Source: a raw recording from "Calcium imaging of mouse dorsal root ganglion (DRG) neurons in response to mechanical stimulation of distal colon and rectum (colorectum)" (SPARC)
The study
The authors image whole mouse DRGs, kept ex vivo and still connected to the colorectum, while stimulating the gut by distension, fluid flow along its lining (mucosal shear) or chemicals, to map which sensory neurons respond and in which ganglia.

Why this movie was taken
It is one of many routine recordings across ganglia, mice and stimuli, not chosen for its content. It shows an L1 DRG from mouse 20200828 (zymosan group; sex and age not given). VGLUT2 sensory neurons express GCaMP6f (brighter when calcium rises); widefield. The stimulus, read from the file name, is probably graded colorectal distension (15 to 60 mmHg); onset times are not recorded. Left: fluorescence as deposited, reduced in size. Right: same field, aligned, each spot's rise over baseline relative to its surroundings (black none, white 6%), lightly smoothed; it hides field-wide changes, and focus shifts, movement, debris or dust can light it up. 175 frames, one in 7 of 1225, so brief events can be missed; no time stamps (complete recordings last about 30 to 35 s). Scale unknown. Only a small share of a ganglion's neurons serve the colon.

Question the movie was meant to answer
Do any neurons in this ganglion change calcium during colorectal stimulation, and if so which, when and for how long?

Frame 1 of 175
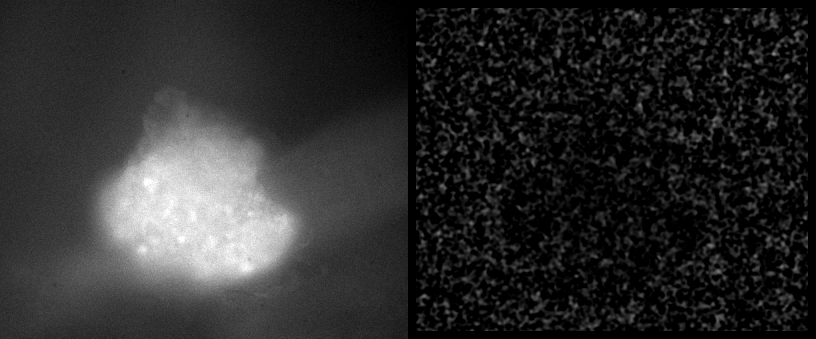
The ganglion is at rest: no sensory neuron stands above its own baseline yet. This L1 DRG is a packed cluster of sensory cell bodies, and the fainter bands leaving it on two sides are probably its spinal nerve and root, the route by which colonic signals would arrive. Each neuron sends one branch to the periphery and one to the spinal cord. In colonic afferents, distension stretches endings in the gut wall and opens mechanically gated channels; if the ending reaches threshold, spikes travel to the ganglion, invade the soma and open voltage-gated calcium channels. GCaMP6f then brightens within a fraction of a second and fades as calcium is cleared, so it reports firing indirectly.

The experiment asks which cells respond as pressure rises, and whether they fire briefly or throughout. L1 belongs to the thoracolumbar (splanchnic) supply, and most of its neurons serve other tissues, so few or no responders would be unsurprising. Zymosan, an inflammatory agent, may have sensitised some endings.

Several somata already glow brighter than their neighbours, yet the rise map holds only fine grain, weaker over the ganglion than off it, as expected for noise measured against a brighter baseline. Their brightness therefore probably reflects more indicator, higher resting calcium or a shallower position, not a response.

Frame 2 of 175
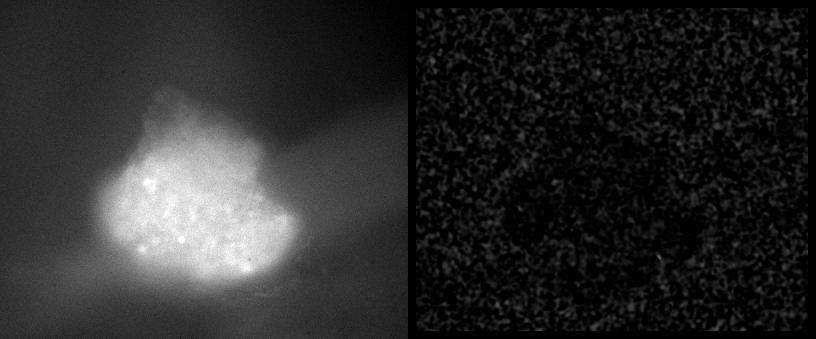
The sensory neurons stay at rest: no cell body rises above its baseline over this interval, probably about a fifth of a second. That is long enough for GCaMP6f to begin reporting a burst of spikes, so colonic input has probably not yet driven any visible soma to fire strongly, although a single spike or a deep cell could go undetected.

The one spot that stands out is a faint sliver beside a bright soma at the ganglion's lower margin. Calcium entering a firing neuron should fill its whole rounded body, whereas this is thin and one-sided, so a slight tissue shift at the soma's edge is more likely; a cell filling in and persisting there would change that reading.

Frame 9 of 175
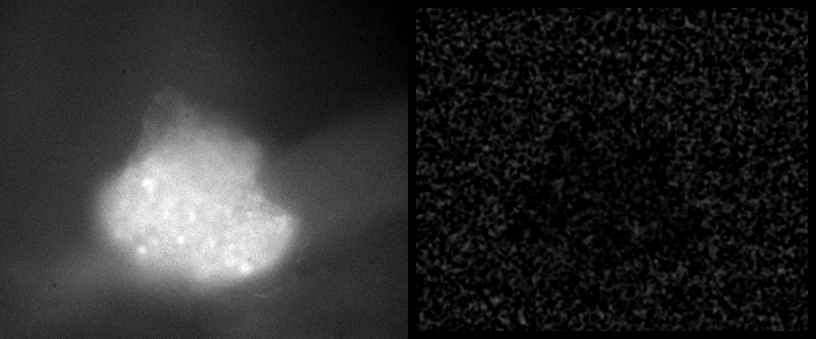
The ganglion moves as one body while its neurons stay quiet. Over about the last half second of this interval of roughly 1.3 seconds, the whole tissue slides by nearly a tenth of a soma's width relative to the dark specks fixed in the optics, and no soma shows a calcium rise. Because the ganglion is still tethered to the colorectum, the first filling of the gut could tug it this way, but handling or a disturbance of the bath would do the same. If this is the start of distension, no visible afferent has yet fired strongly; a cell that needs higher pressure, or a burst just beginning, would not show so soon.

The sliver at the lower margin stayed thin and has now nearly gone without ever filling the neighbouring cell body, which weakens a neuronal explanation and fits tissue sliding past a dark speck lying there.

Faint patches now appear over the bright soma on one flank of the ganglion and in the opposite lobe. They barely exceed the noise and coincide with the shift, so movement is likelier than firing. A soma that keeps brightening there would argue otherwise.

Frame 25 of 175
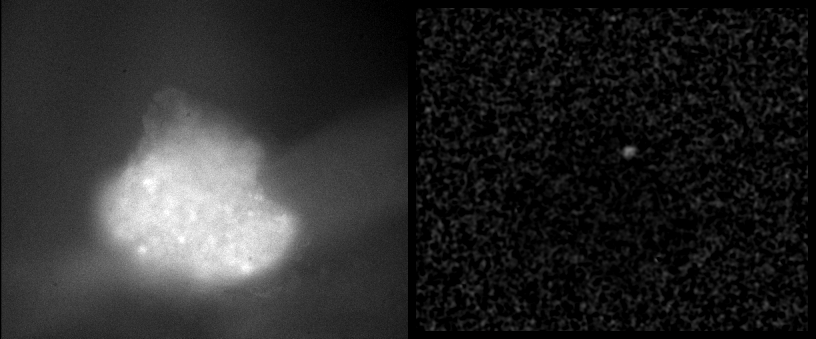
One sensory neuron has probably begun to fire: a compact patch the size of a cell body now stands about 3% above baseline inside the ganglion, in its upper part on the side facing the nearby nerve or root band. It was indistinguishable from noise about half a second earlier, after roughly 2.5 seconds of quiet. That abrupt onset fits spikes invading a soma and opening its calcium channels. The rise is small probably because out-of-focus light from neighbouring cells dilutes it, so it says little about how strongly the cell fires.

The ganglion has meanwhile held its shifted position since the start of the interval, so the cell starts about 3 seconds into that displacement and not with the movement itself. The patch is also rounded, and brighter somata elsewhere do not light up with it, so movement is a weak explanation. The faint patches noted earlier on the flank and opposite lobe did not build, supporting the non-neuronal reading.

If the shift marks a first, held distension, this could be a colonic afferent that responds late, perhaps as the gut wall creeps or contracts around it, but spontaneous firing is also possible. Whether its calcium stays raised will show if firing is brief or sustained.

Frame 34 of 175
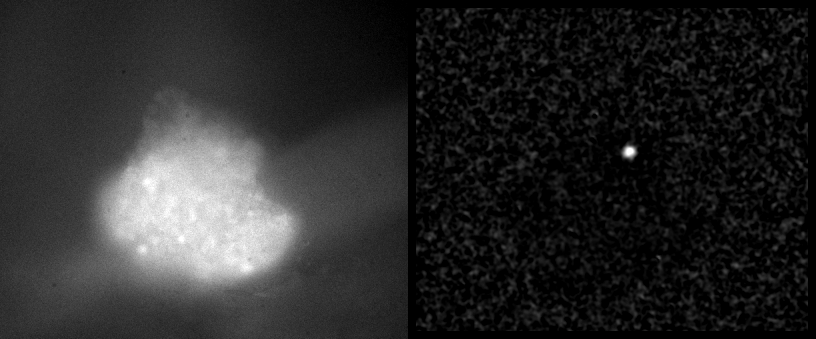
The same sensory neuron has fired again, and harder, just as the ganglion springs back to its starting position. Its calcium held an uneven plateau for about a second, then roughly tripled over about 0.6 seconds to around 11% above baseline, well beyond the map's 6% ceiling. The step up from an already raised level suggests a new burst or a higher spike rate, with calcium entering before the earlier load was cleared. The plateau could mean occasional spikes kept topping it up, or simply slow clearance from a large soma.

The tissue had been displaced for between 4 and 5 seconds and returns within about 0.4 seconds, as the burst begins. If the displacement reflects a pressure step, the cell fires hardest at its release. Unloading could deform the ending in a new way, or the gut wall could contract on emptying; muscular afferents are activated by contraction in other work (PMC6288476). One coincidence could still be chance, and irregular spontaneous firing would look similar.

The signal stays round, fixed and cell-sized while brightening, which movement would not produce. No other soma joins it. The sliver at the lower margin remains faint and thin, still unlike a firing soma.

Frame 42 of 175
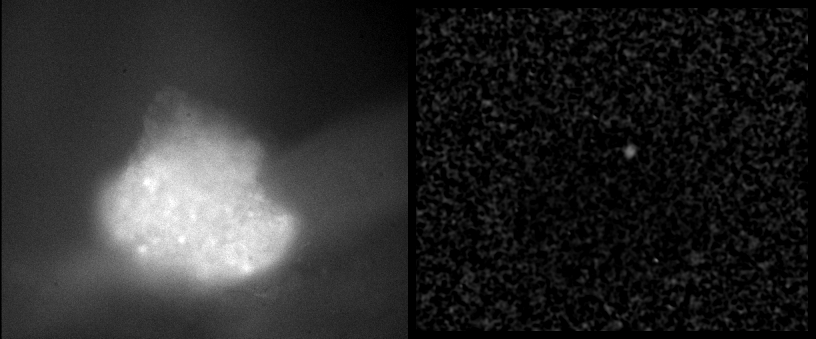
The active sensory neuron stops firing hard and clears calcium quickly, then fires a further, weaker burst as the ganglion is displaced a second time. Its calcium loses half of its rise in about 0.5 seconds and falls to less than a third within a second. It then jumps back up by more than half within about 0.2 seconds, and is now slipping again.

That second rise comes within about 0.2 seconds of the whole ganglion moving again, in the same direction as before and slightly further. The cell has therefore fired at the end of one displacement and at the start of the next, which makes a link to the gut's mechanical state likelier than a purely spontaneous bout, though two coincidences cannot prove it.

Such a fast fall means pumps and buffers remove most of the calcium promptly once spikes slow. That makes slow clearance, which I offered for the earlier plateau, less likely; occasional spikes probably maintained it.

No second soma joins in. New faint streaks along the lower edge lie beyond the ganglion and arise with the displacement, so they are not neurons firing.

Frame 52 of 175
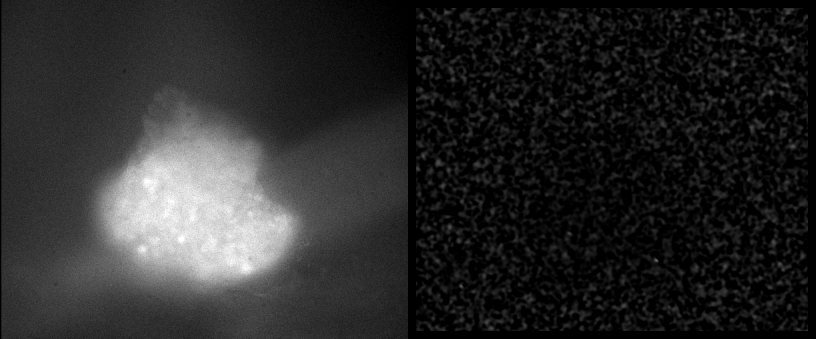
The one active sensory neuron has nearly stopped, although the ganglion is still held in its displaced position. Its rise drops to about 1% within roughly 0.6 seconds and then lingers there for more than a second, small but above the scatter of other patches of ganglion. Pumps and buffers evidently remove most of the load quickly; the remainder could be a slower phase of clearance or a few spikes too sparse to resolve. My expectation that the cell would keep bursting did not hold over this interval.

The strong part of the bout lasted roughly 4 seconds, with one large burst and a weaker one. If the displacement reflects distension, the cell has gone almost silent while the gut is still stretched, so its ending has probably adapted or the gut wall has relaxed around it. In other work, splanchnic muscular afferents adapt faster to held distension than pelvic ones, and mesenteric afferents, which are confined to the splanchnic supply, often adapt rapidly (PMC6288476). A spontaneous bout could also simply end.

No neighbouring neuron has taken over, so visible activity remains confined to this single cell.

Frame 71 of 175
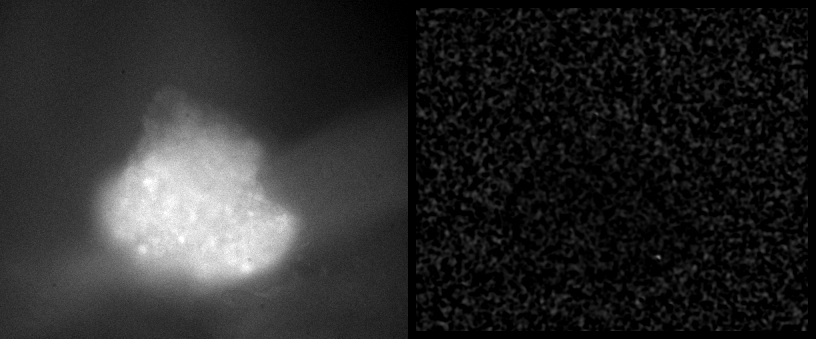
The ganglion goes quiet and then springs back again, this time without any neuron answering. The small residue of calcium in the neuron that fired earlier is gone by about 0.6 seconds into this interval of roughly 3.5 seconds, and the cell then stays within the noise; no other soma rises above its baseline. It has probably stopped firing bursts, although isolated spikes could still go undetected.

A little over a second before the interval ends, the whole tissue returns to its starting position within about 0.2 seconds, after another 4 to 5 seconds displaced. The sliver at the lower margin fades at the same moment without ever filling the neighbouring soma, as expected if it marks tissue sliding past a fixed speck.

Two displacements of the same length look more like an imposed, stepped stimulus than like drift. If they are pressure steps, the neuron burst at the release of the first but ignores the release of the second, so it does not signal release as such. Its ending may have adapted, or the gut wall may have settled so that it is no longer strained. A spontaneous bout that ended would look the same.

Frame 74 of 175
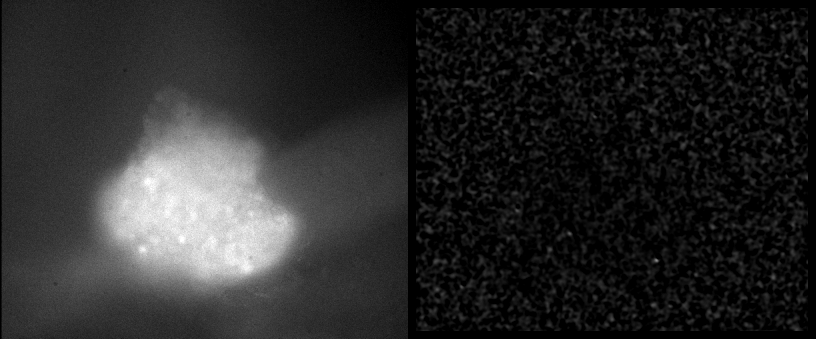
The ganglion is displaced for a third time, and its neurons stay silent. Within about 0.2 seconds the tissue slides by about a sixth of a soma's width, further than before, yet over this interval of roughly half a second the neuron that fired earlier remains within the noise and no other soma fills with calcium. It answered the start of the second displacement within about 0.2 seconds, so a similar response should have begun to show by now.

Several tiny bright points now appear over the ganglion, some beside somata that were already bright, and the sliver at the lower margin fades and returns. All are much smaller than a cell body and appear with the movement, so they are not firing. One dark speck fixed in the optics lies at the sliver, which strengthens the earlier non-neuronal reading.

The three displacements begin at equal intervals of about 6 seconds, last 4 to 5 seconds where complete, and grow. That is what graded gut distension would produce in tethered tissue; in a comparable preparation the colorectum is distended in 5-second steps of 15, 30, 45 and 60 mmHg (PMC6513768). The movement is therefore probably a usable, indirect marker of the stimulus.

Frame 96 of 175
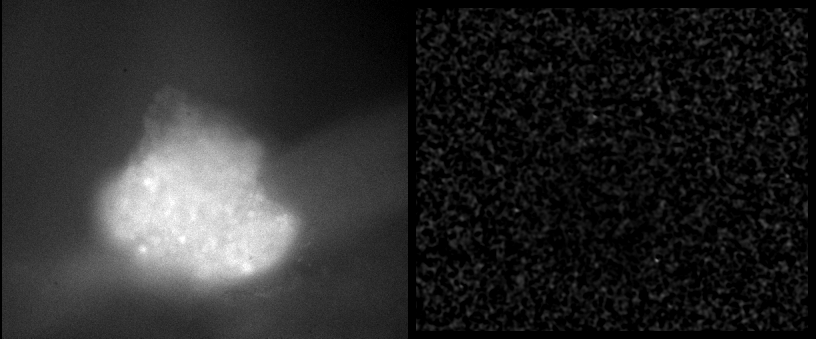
The ganglion stays displaced through nearly all of another four seconds, yet the neuron that fired earlier remains within the noise. Its silence has now lasted more than twice as long as its bout. If this held displacement is a third, stronger distension, the cell is not following pressure upward. In lumbosacral ganglia, low-threshold muscular afferents respond at all four pressure levels and high-threshold ones at every level from 30 mmHg (PMC6513768); a cell that fires early and then ignores a larger step fits neither pattern. Its ending has probably adapted, the gut wall around it may have settled, or the bout was spontaneous.

A faint, soma-sized patch flickers for roughly two seconds in the lobe beside the nerve or root band. It reaches only about 1%, no more than the strongest soma-sized noise elsewhere, and it lies near the lobe's edge, where movement can create false rises. A weak second neuron is therefore possible but not established; a return at the same place would favour one. The tiny points persist without filling any cell, consistent with the tissue being held away from its resting position.

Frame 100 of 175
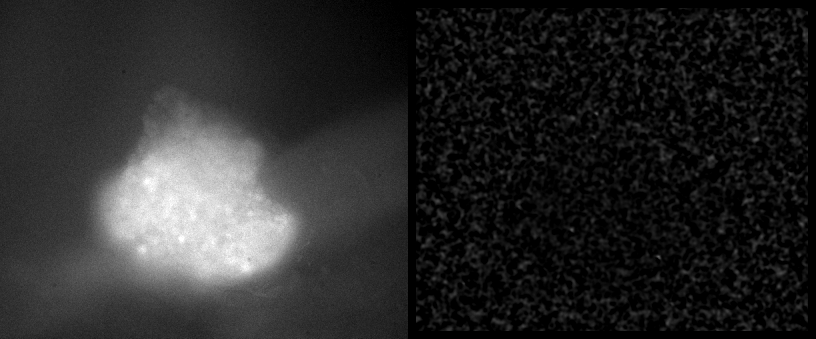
The ganglion returns to its starting position, ending the third displacement, and no neuron answers. Over roughly 0.8 seconds the tissue slides back and most of the tiny points fade together, while the neuron that fired earlier remains within the noise and no other soma fills with calcium. The third displacement lasted between 4 and 5 seconds, like the two before it, which supports an imposed step and argues against drift. If it was a distension, its release evoked no burst of the kind seen at the end of the first.

The faint soma-sized patch in the lobe fades during the same return and does not recur, so movement or noise remains its likelier explanation, though a weakly driven afferent that stopped with the stimulus would do the same.

The slight flicker that still stands out lies mostly beyond the cell bodies, over the dim nerve or root band and the background. One speck over the band persists across the last two samples, but it barely exceeds the grain and does not extend along the band, so it is not evidence of spikes travelling in axons.

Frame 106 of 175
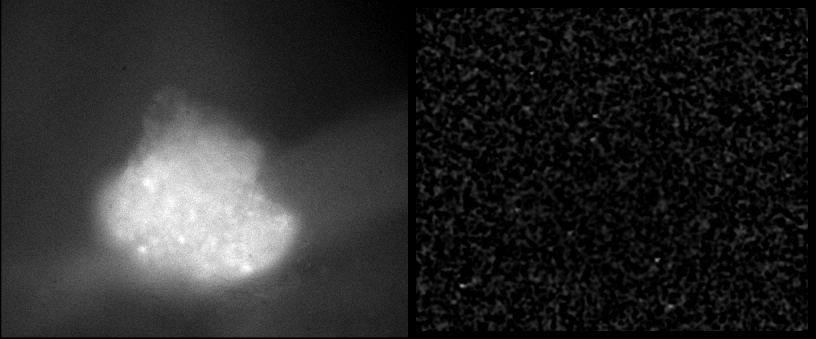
The ganglion is displaced a fourth time, more strongly than before, and its neurons have not yet answered. Over roughly 1.2 seconds the neuron that fired earlier remains within the noise, and no other soma fills with calcium.

Within the last 0.2 seconds the whole tissue slides by more than a quarter of a soma's width. Several pinpoints light up together over the ganglion, at the sliver on its lower margin, and well beyond the cell bodies. One of those outside coincides with a dark speck fixed in the optics, so these points are the image shifting against such specks. A volley recruiting several neurons would instead fill rounded somata and stay within the ganglion.

This onset again follows the previous one by about 6 seconds. Four evenly spaced displacements of growing size match the four pressure steps expected from the file name, so this is probably the strongest distension, although the pressure itself is not recorded. It has not yet driven a visible neuron to fire strongly. A response could still be building, since a burst beginning this late might not have brightened its soma.

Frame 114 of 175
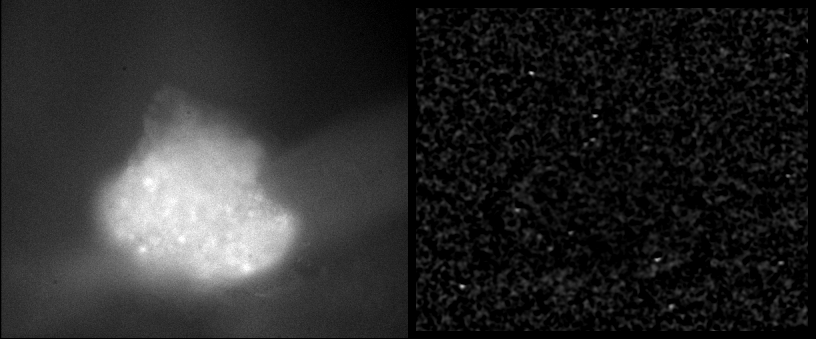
The ganglion's neurons stay silent for roughly another 1.5 seconds while the tissue is held at its largest displacement: the cell that fired earlier remains within the noise, and no other soma fills with calcium. The last note left open a response just beginning; a strong burst would have brightened its soma by now, so none has probably started in a visible cell.

The same pinpoints persist and mostly sharpen, without spreading into cell bodies, and the one coinciding with a dark speck well outside the ganglion strengthens with them. Calcium in a neuron could not link those places, whereas a held displacement against fixed specks does. Diffuse brightening along the lower edge and one flank barely exceeds the grain and has no soma shape, so movement or focus change is likelier.

The abrupt start and steady hold argue against drift and fit a gut held at a new tension. If this is the top pressure step, neither the earlier responder nor a high-threshold afferent is visibly driven by it in this focal plane.

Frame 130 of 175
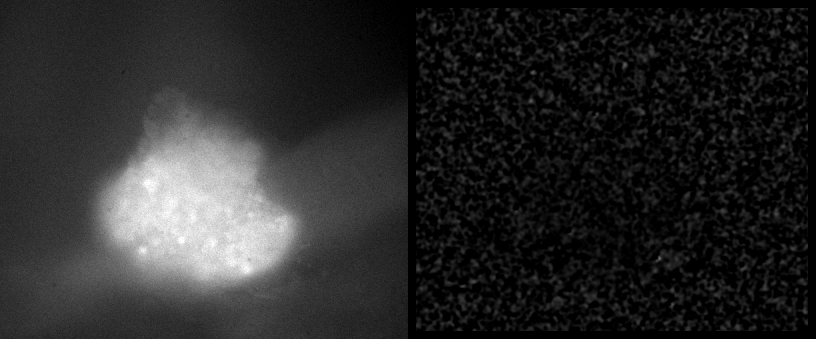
The ganglion's neurons stay silent for roughly another 3 seconds, through the end of the fourth and largest displacement: the cell that fired earlier remains within the noise and no other soma fills with calcium. Its silence now lasts around four times as long as its bout, so firing strong enough to see remains a single episode in a single cell.

The tissue has now sprung back to near its earlier position. The pinpoints, over the ganglion and far outside it, hold for most of the interval, then nearly all vanish together within about 0.6 seconds, leaving only a trace at the sliver. Neurons clearing calcium would not fade in step with spots off the tissue. This displacement, like the other three, lasted between 4 and 5 seconds, which fits an imposed pressure step far better than drift or chance handling. If so, neither the onset nor the release of the strongest step evoked detectable firing here, so the earlier bout at the first release was not a reflex of movement alone: larger movements have since passed over the same soma without lighting it.

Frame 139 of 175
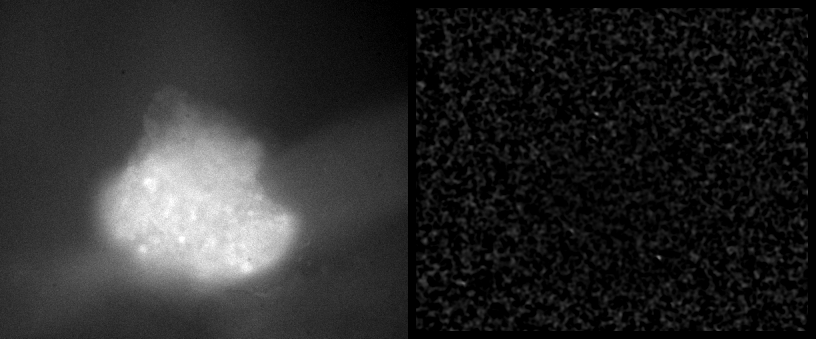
The ganglion's neurons stay silent for roughly another 1.7 seconds: the cell that fired earlier remains within the noise, and no other soma fills with calcium.

The tissue stays close to its resting position. The sliver at the lower margin persists, and small points near the ganglion's upper edge, among the cell bodies and over a dark speck well outside it flicker up, but none reaches the size of a soma. They are much weaker than during the last displacement and come with only slight jitter, so they do not mark a new step.

If the displacements were distensions, the gut is now probably unloaded, and the silence shows that no visible neuron keeps firing after the strongest stretch. A lasting afterdischarge, which inflammation might promote in sensitised endings, is therefore not seen in this focal plane.

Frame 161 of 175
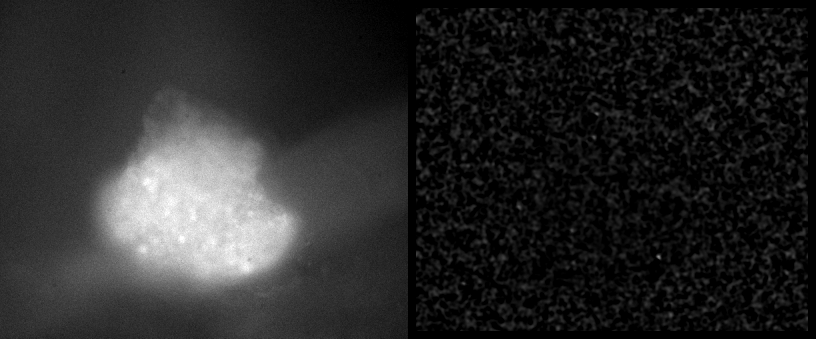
The ganglion's neurons stay silent for roughly another 4 seconds: the cell that fired earlier remains within the noise, and no other soma shows a sustained calcium rise. Its silence now lasts about five times as long as its bout.

The tissue now stays still apart from slight jitter. A fifth displacement would have been due soon after the interval began if the sequence had continued at about 6-second intervals, and none came, so the stimulus has probably ended. Silence here therefore says little about whether the cell adapts or lacks drive; it shows only that this neuron has no detectable ongoing discharge at rest. That makes a cell that regularly bursts on its own somewhat less likely, without excluding a rare spontaneous bout.

The point well outside the ganglion soon fades, while the sliver at the lower margin weakens and recovers without ever filling a cell body. A faint speck on the ganglion's flank appears only at the end. It is smaller than a typical soma and barely exceeds the grain, so noise or movement is likelier than a new burst, but a neuron just starting to fire cannot be excluded unless it fails to grow.

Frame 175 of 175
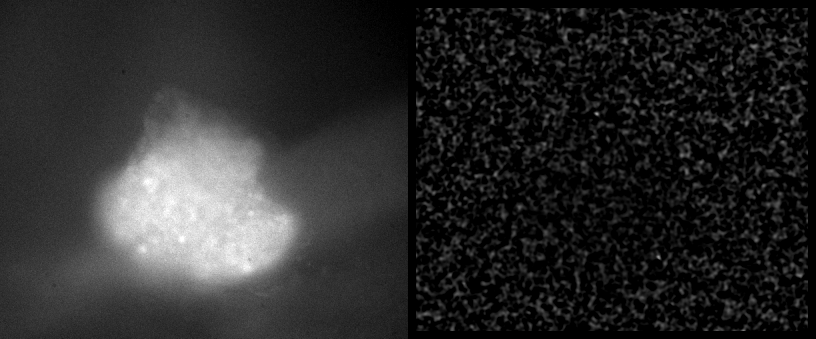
The ganglion ends the recording silent: over roughly the last 2.6 seconds the neuron that fired earlier stays within the noise and no other soma fills with calcium. The faint flank speck did not grow, so it was probably not a neuron starting to fire. Points over a fixed dark speck outside the ganglion and near its upper edge flare and fade without reaching cell size, while the tissue itself stays in place. The coarser grain in the last frame is strongest off the tissue, so it is noise, not recruitment.

Overall, one visible neuron showed a clear response, an uneven bout of about 4 seconds starting roughly 4 seconds in, and then about 24 seconds without a detectable burst. The tissue moved in four evenly spaced steps of growing size, probably the four distensions. The neuron began late in the first, burst at its release, fired again at the onset of the second and ignored the third and fourth. That suggests an ending briefly strained by the changing gut wall, such as a rapidly adapting splanchnic afferent, and not a cell that grades pressure. Without recorded pressures or a repeat, a spontaneous bout cannot be excluded, and deep cells or isolated spikes could have been missed.

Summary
DRG sensory neurons carry signals from the periphery to the spinal cord. If distension drives a colonic ending past threshold, its spikes also invade the soma, calcium enters, and GCaMP6f brightens. Times here are approximate, assuming a 30 to 35 s recording.

The tethered ganglion was displaced four times relative to dark specks fixed in the optics: frames 8 to 31, 40 to 64, 73 to 97 and 106 to 129. Each displacement lasted 4 to 5 s, they began about 6 s apart, and they grew from about a tenth to over a quarter of a soma's width. They are probably the four pressure steps.

One neuron in the ganglion's upper part began to fire about 3 s into the first step (frame 23, about 4 s). Its calcium then roughly tripled, to about 11% above baseline (frame 34), as the tissue sprang back. It fell, rose again within about 0.2 s of the second step (frame 40), and dropped to about 1% by frame 45 while that step was still held. It was within the noise by frame 55.

No visible neuron clearly fired during the third and fourth steps or afterwards. Pinpoints that came and went on and off the tissue followed the displacements, so they are movement.

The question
The movie answers it partly. One neuron clearly changed calcium, for about 4 s starting roughly 4 s in. Frame 25 shows its early rise, frame 34 its peak, frame 42 the weaker second burst, and frame 52 the last small residue. The patch was round, fixed and cell-sized, and larger movements later did not light it, so movement does not explain it. No second neuron responded convincingly; a faint patch of about 1% near frames 85 to 96 stayed at noise level.

Whether distension caused the response is likely but unproven. The four displacements match the 15, 30, 45 and 60 mmHg steps of 5 s used in a comparable preparation (PMC6513768). A companion recording of this ganglion (20200828_L1_Lyr1_2d), apparently at another focal depth, shows the same sequence, and one soma there fires during the first, third and fourth displacements. Here the bout spans the first release and second onset, but pressure is not recorded and the bout did not recur. Deep cells, isolated spikes, brief events and field-wide changes could have been missed.

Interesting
1. The neuron fired at changes of gut state and did not grade pressure: late in step one, hardest at its release, again at the onset of step two, then not at all. Low-threshold muscular afferents answer all four steps and high-threshold ones the upper three (PMC6513768), so it fits neither. Mesenteric afferents, specific to the splanchnic supply, often adapt rapidly (PMC6288476), and a brief gut contraction is another candidate. The timing is fairly secure, the cause is not. Recorded pressure, repeated distensions and cutting the nerve would test it.

2. Most of its calcium cleared fast, halving in about 0.5 s, but about 1% lingered for roughly 2 s after the second burst. The earlier plateau therefore probably needed continuing spikes, while the tail could be slow clearance or sparse firing. I am moderately confident, given the subsampling. Nerve shocks of known number and rate, imaged at full speed, would calibrate it.

3. The responder was not conspicuously bright at rest, while the brightest somata never clearly responded. Resting brightness may reflect indicator level, depth or raised calcium rather than readiness to fire. The observation is fairly secure, but one responder cannot establish a rule. Potassium depolarisation, ionomycin calibration and colonic retrograde labelling would test viability, indicator level and target.

